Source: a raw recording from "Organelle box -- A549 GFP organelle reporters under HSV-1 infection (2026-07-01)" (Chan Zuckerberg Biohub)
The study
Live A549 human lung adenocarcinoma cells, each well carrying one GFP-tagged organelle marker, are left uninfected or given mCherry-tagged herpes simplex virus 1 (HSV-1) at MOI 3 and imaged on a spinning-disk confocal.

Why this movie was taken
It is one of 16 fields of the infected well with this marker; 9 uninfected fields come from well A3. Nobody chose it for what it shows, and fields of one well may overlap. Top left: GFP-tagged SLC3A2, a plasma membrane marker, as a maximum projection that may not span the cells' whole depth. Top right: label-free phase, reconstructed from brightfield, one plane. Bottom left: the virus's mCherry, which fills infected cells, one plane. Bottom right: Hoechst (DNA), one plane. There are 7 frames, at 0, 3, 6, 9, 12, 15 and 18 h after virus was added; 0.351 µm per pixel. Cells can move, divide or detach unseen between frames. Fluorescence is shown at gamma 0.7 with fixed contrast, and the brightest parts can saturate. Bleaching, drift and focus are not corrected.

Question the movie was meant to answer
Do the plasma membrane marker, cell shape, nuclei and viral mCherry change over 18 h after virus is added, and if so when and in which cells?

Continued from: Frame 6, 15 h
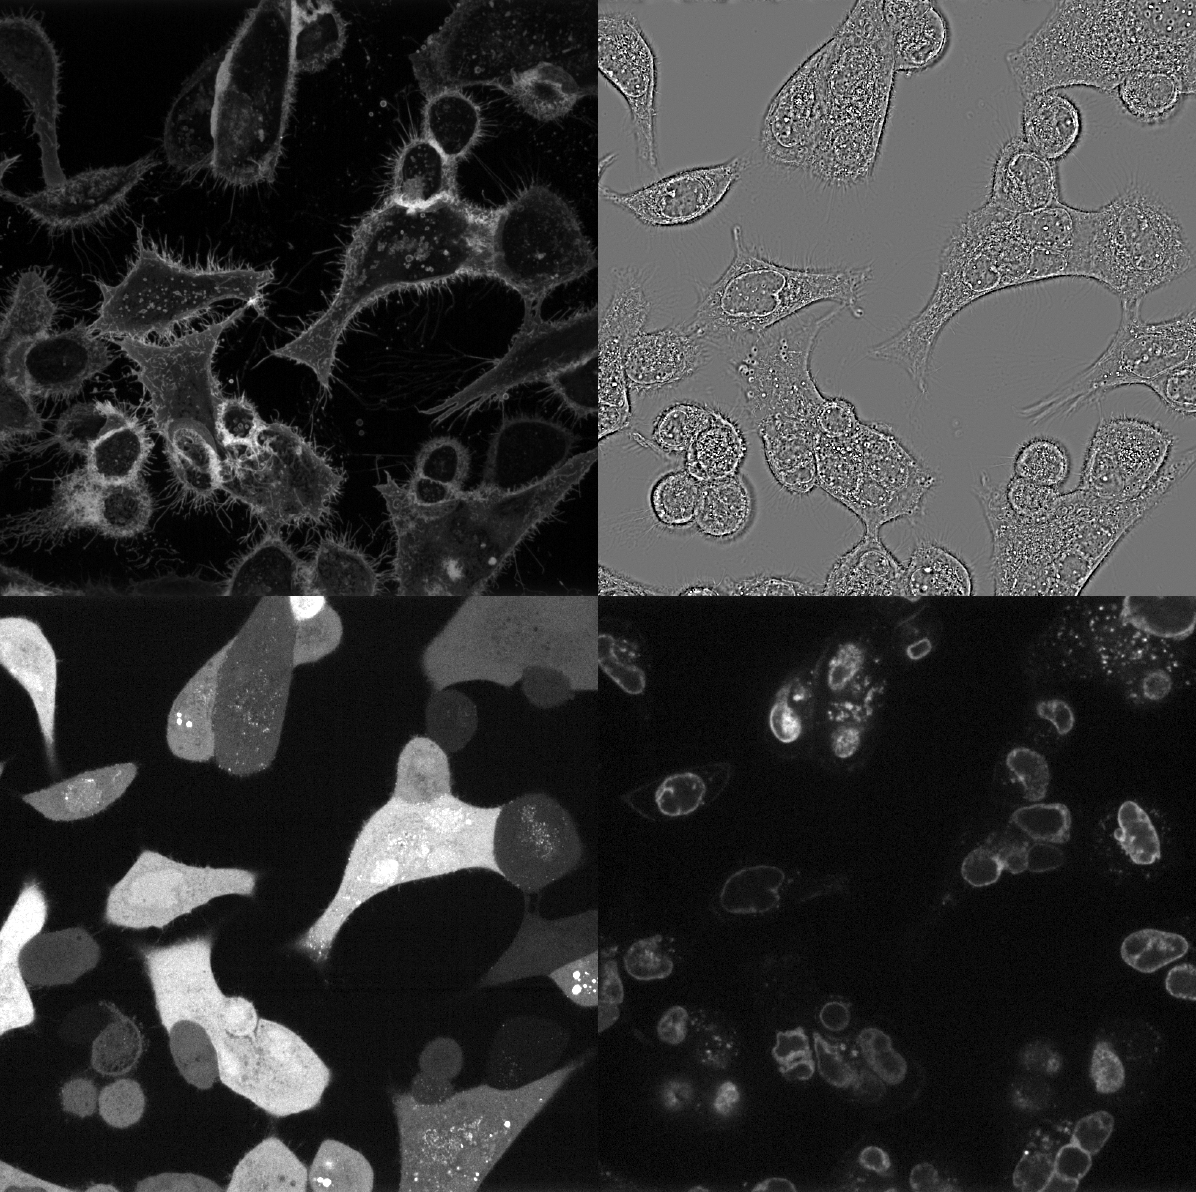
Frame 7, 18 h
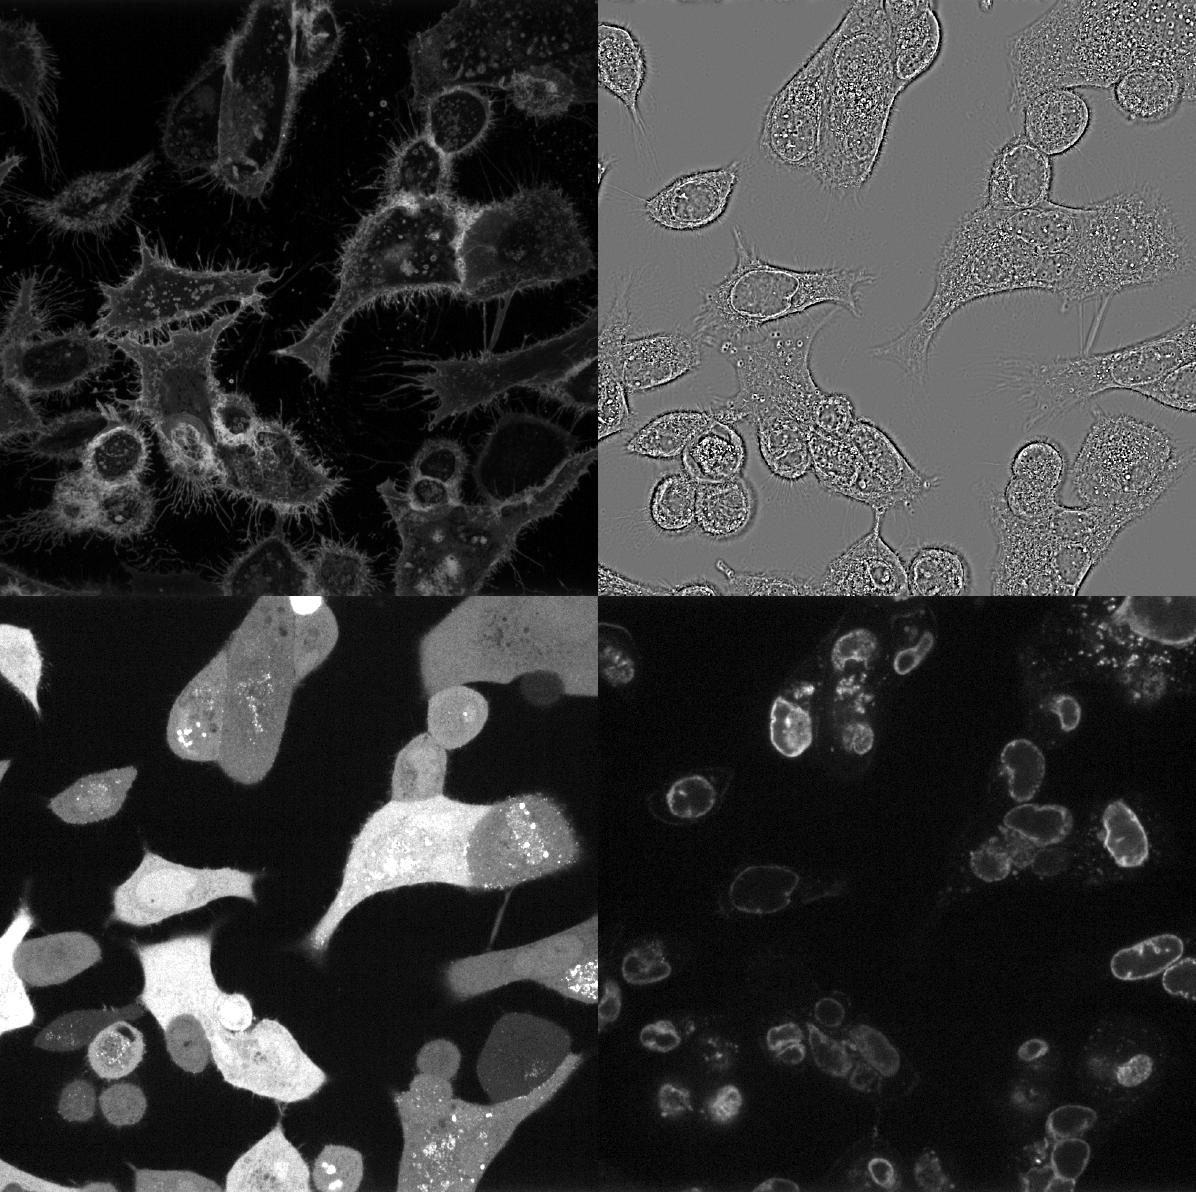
The late responders are now catching up, so infected cells remain out of step at 18 h. The filled-nucleus cell beside the syncytium-like body has gained about three- to fourfold in mCherry, with enlarging puncta, and its chromatin has moved further to the nuclear rim. It has also spread from a disc into a flat sheet. SLC3A2 thickens where it meets the body, but the sharp mCherry step persists, so contact and overlap still have not mixed their cytoplasm. The rounded cell above has brightened even more, about eightfold, fitting rapid viral expression after a delayed start.

Puncta also build up near nuclei in several cells, perhaps as vesicles or protein aggregates; this marker cannot distinguish them.

The lower-left cell with the bright edge now contains several times more mCherry, grainy and packed around a dark vacuole, as expected if it makes the reporter itself. Its rounded neighbour, only just positive at 15 h, has brightened and re-spread, so that rounding was not death. The two cells below it, with clumped Hoechst, stay rounded and their fate is open. Widespread lysis is still absent.

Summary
HSV-1 is known to take over transcription, build replication compartments in the nucleus and remodel the cytoskeleton and membranes. At 0 h these A549 cells formed a patchy sheet, with SLC3A2 outlining their contacts; neither 0 nor 3 h showed mCherry. Between 3 and 9 h the sheet retracted into spindles and rounded bodies, leaving SLC3A2-lined fibres: cell cover fell from about 86% of the field to 61% at 6 h and 44% at 9 h. Uninfected fields instead spread and gained nuclei. At 6 h mCherry was clear in only three cells or masses. In the triangular cell, chromatin had already moved to a rim and partitions around dark spaces, as expected of replication compartments. Viral expression spread to several retracted cells by 9 h and to most of the population by 12 h. At 9 h two neighbours on the right became one multinucleate body, probably by fusion. From 12 to 18 h some cells re-spread or extended arms while late responders brightened. By 18 h nearly all visible cells made mCherry, at very unequal levels, without widespread lysis.

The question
Largely answered. All four features change: retraction spreads between 3 and 9 h, mCherry appears between 3 and 6 h and spreads through 18 h, and chromatin margination appears in the triangular cell at 6 h, then in the spindles and late responders (9–18 h). Shape change preceded clear mCherry in the central spindle, and chromatin remodelling preceded strong mCherry in the tall spindle. Three uninfected fields show no such retraction, no mCherry and no general margination, so these changes go with virus addition, though they come from one uninfected well. SLC3A2 shifts from junctional networks to isolated, spiky outlines. Its mean level over cells falls about 40% by 18 h, against a loss of at most about 17% in the uninfected fields, so bleaching alone is an unlikely cause; lost overlap, changed height or focus, and true loss remain possible. Hoechst also dims in uninfected cells, so its brightness alone is not evidence of infection. Three-hour sampling blurs timing.

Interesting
1. Fusion appears selective. The right-hand body seems to have formed from two cells, yet its mCherry still steps sharply at the filled-nucleus neighbour at 18 h. Fusion may require enough viral glycoprotein or a permissive partner; widespread syncytia are known from viruses with mutations that make gB overactive (PMC8472851). Moderately confident; mix cells carrying two cytoplasmic dyes, image every few minutes and block fusion with gH- or gB-specific antibodies.

2. Early onset did not fix later output. Of the three clear early positives, the lower mass became one of the brightest, but the triangular cell levelled off and by 15–18 h was dimmer than the later central spindle and right-hand body. It may have received fewer genomes, restricted late expression or lost protein. Fibroblasts infected with HSV-1 also vary in both timing and rate of viral expression (PMC6570482). Confident in the ranking, not the cause; track single cells and count viral genomes and late transcripts by FISH.

3. SLC3A2-positive spots, rings and discs become conspicuous over infected cell bodies from 12 h. Their density roughly triples from 0 to 18 h here and doubles in another infected field, but does not rise clearly in three uninfected fields. They could be internalised marker, altered secretory compartments or surface folds. Moderate confidence that they go with infection, low confidence in what they are, since this is a projection; use z-stacks, surface-only antibody staining and endosomal or Golgi markers.

